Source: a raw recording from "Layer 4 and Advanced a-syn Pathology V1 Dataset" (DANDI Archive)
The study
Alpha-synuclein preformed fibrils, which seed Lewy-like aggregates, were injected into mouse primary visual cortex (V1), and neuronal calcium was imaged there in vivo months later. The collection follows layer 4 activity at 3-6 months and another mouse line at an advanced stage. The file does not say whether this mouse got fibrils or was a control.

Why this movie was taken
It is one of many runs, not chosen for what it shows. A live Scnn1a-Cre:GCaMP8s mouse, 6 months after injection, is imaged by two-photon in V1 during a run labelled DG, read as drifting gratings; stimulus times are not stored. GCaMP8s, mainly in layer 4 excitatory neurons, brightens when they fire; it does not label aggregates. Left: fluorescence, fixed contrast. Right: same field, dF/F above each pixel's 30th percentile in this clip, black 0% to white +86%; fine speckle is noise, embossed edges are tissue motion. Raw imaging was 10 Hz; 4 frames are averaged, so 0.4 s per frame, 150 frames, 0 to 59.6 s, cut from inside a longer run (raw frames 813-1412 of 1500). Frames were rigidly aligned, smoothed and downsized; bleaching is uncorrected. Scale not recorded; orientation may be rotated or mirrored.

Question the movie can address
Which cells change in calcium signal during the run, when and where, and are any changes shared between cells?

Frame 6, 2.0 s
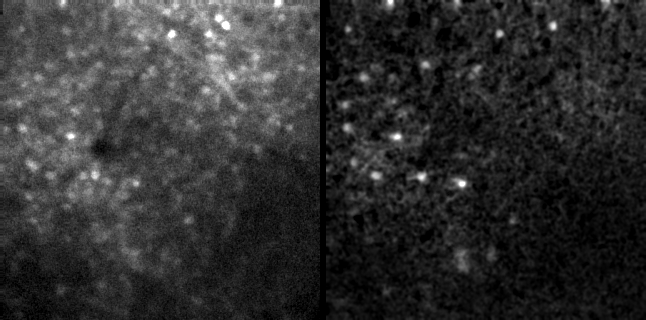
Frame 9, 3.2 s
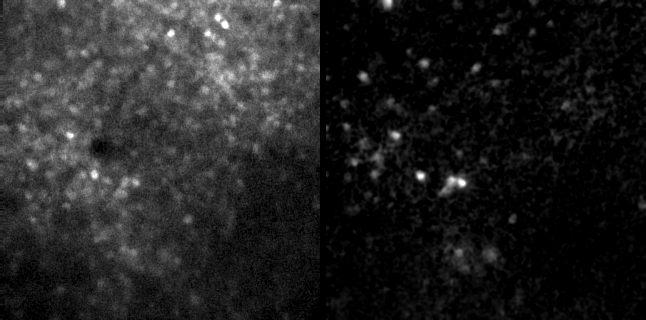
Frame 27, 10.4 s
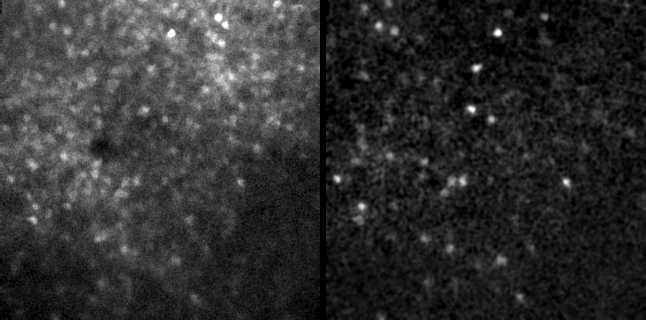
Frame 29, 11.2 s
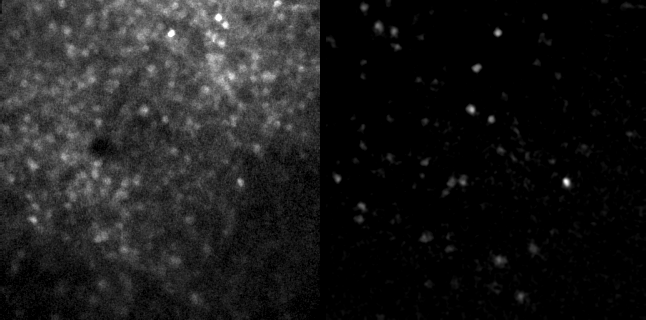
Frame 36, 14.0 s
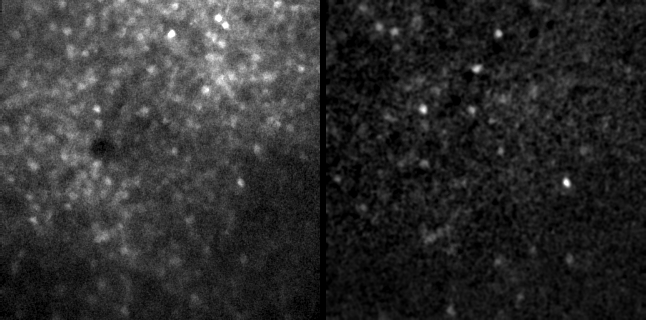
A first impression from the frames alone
Shared cell onsets may sit near multiples of 4 s, about half a cycle before the diffuse peaks. The notes' near-coincident onsets fall at 0.4, 24.0, 31.6-32.4, 35.6, 39.6, 52.0 and about 56 s, all within about 0.4 s of a multiple of 4 s. The diffuse peaks fall near 2 s after such multiples. The summary found that individual onsets do not follow the rhythm, so perhaps only population events do: cells would fire first and neuropil would swell later within one stimulus cycle. Onsets at 5.2, 25.2 and 47.2 s do not fit, and I chose the events after seeing the movie, so this is a hypothesis.

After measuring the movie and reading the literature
Shared cell onsets keep no reliable 4 s time
In this mouse visual cortex recording the overall glow pulses every 4 s, but an automatic count of when cells switch on shows no reliable preferred moment in that cycle, and the one weak lean, among the strongest events, does not repeat in three other recordings.

The two decisive tests, all 1500 raw frames and the stimulus log, could not be run. Within this clip the claim fails on all onsets and survives only as a weak lean among the strongest.

Layer 4 cells in this field switch on in small groups while the whole field brightens every 4 s. The proposal was that the groups come first, near multiples of 4 s, and the glow half a cycle later.

The rhythm is real: 9.5 times local spectral background, steady between halves, present in 3 of 3 other grating runs and 0 of 2 spontaneous runs. Stimulus pacing is inferred; no times are stored.

The cellular part is not supported. Of 186 automatic onsets, 32 (17%) fell half a cycle before the diffuse peak, where 19% were expected, with no 4 s locking (p = 0.84). Of 13 automatic population events, 6 lay near a multiple of 4 s. Some listed times hold up, above all 39.6 s with 28 onsets, but 52.0 and 56.0 s are at baseline and a burst of 27 at 58.4 s is off phase.

What speaks for the claim: the 73 strongest onsets lean to the proposed phase, one-sided p about 0.02, uncorrected, though only 18 are in the window. The lean comes mostly from the second half and weakens without two frames in two of three corrections. None of the 3 other grating runs shows it (p 0.25-0.91). In the sister run of this mouse, only a biased ratio measure hints at agreement (p 0.049 and 0.069).

Order in time is open. Around strong onsets the average diffuse signal is high at once (1.8%) and again 1.6-2 s later (1.4%). Event by event, the steepest diffuse rise fell within 0.8 s of 6 of 10 population events and 1.2-2.4 s later in 4 of 10, as for arbitrary frames. Zero-lag correlation may be contamination. So I find no evidence for a delay, not proof against one.

The method can see locking: in mouse 1270 onsets ride on the diffuse rise (p 0.001-0.018), though not with the ratio. That is one of four grating runs and should not be generalised. Locking of 1-3 cells per cycle could be missed.

Fifteen cycles make chance alignment likely. Cells also stand out more against a dim background, which may have guided the eye (inference). The nearest opened paper reports reliable neuropil beside less reliable cells in layer 2/3 (PMC5519560); no source paper was found.

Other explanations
1. A strongly responding subset fires about half a cycle before the diffuse peak (about 8%). For: 73 onsets at 7 SD, p about 0.02. Against: 18 of 73 in the window; 0 of 3 other grating runs; carried by the second half.
2. Contrast: cells stand out when the background is low, near multiples of 4 s (may contribute, about 35%, overlaps the best explanation; inferred). For: the ratio correlates negatively with the diffuse signal (-0.36 here, -0.60 in the sister run) and gives the most nominal locking. Against: the 7 SD lean also appears with subtraction, and 28 onsets at 39.6 s survive it.
3. Onsets ride on the diffuse rise rather than precede it (about 10% here). For: mouse 1270, p 0.001-0.018 with subtraction or regression. Against: not here (p 0.42-0.84, rising to 0.96 for the ratio), nor in the sister run or mouse 1152, and absent in 1270 with the ratio (p 0.42-0.63). One of four grating runs.
4. An 8 s trial structure (about 10%). For: diffuse 8.3 s, onsets p 0.03-0.05. Against: 7.5 cycles, uncorrected; sister run p 0.15-0.56.
5. Motion or focus (about 5%): jumps at 53.2 and 58.0 s coincide with onset bursts, but these are not the listed events.

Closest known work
Nearest, PMC5519560 (opened, passages): mouse V1 layer 2/3, drifting gratings; neuropil responses stronger, more reliable and more coherent than those of neighbouring cells. Same: a regular diffuse response with irregular cells. Differs: layer 2/3, known stimulus times, other indicators; no half-cycle lag in the passages read. What is left as new: only the unconfirmed half-cycle order.
PMC6971207 (opened, passages): layer 4 excitatory neurons including presumptive Scnn1a-Cre neuropil; soma and neuropil change in opposite directions over days. Same: cell class, dissociation. Differs: amplitude over days, not phase.
PMC8643497 (opened, passages): fibril-seeded mice, somatosensory layer 2/3, raised activity and whisking-related synchrony. Same: fibril seeding, two-photon. Differs: region, layer, no gratings.
PMC6338468 (abstract only): striatal interneurons, neuropil before somata, the reverse order.

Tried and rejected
A quality mask removing up to 40% of frames was too aggressive. The ratio over-corrects. A 0.7 subtraction or fitted slope stays contaminated (zero-lag r 0.93-0.95). A check failed on a code error. My first report said cells and background rise together; the event-level test does not establish that here, so it was withdrawn.
Sensitivity: injected onsets at multiples of 4 s were found at 5 SD in 70% of trials with 4 cells per cycle and 100% with 6, never with 1-2, so 1-3 cells per cycle could be missed. Natural positive control: mouse 1270, VS 0.28-0.42, p 0.002-0.016 at 5 SD, but it fails with the ratio (p 0.73) and is weaker at 7 SD (p 0.05-0.15).
Excerpting and averaging: 60 s is 15 cycles, too few for weak locking; 0.4 s bins limit timing to about a tenth of a cycle and cannot create a 2 s lag. One optical plane mixes cell and background light. The per-clip baseline shapes the visible right panel, from which the reader chose events; my counts used the left panel.

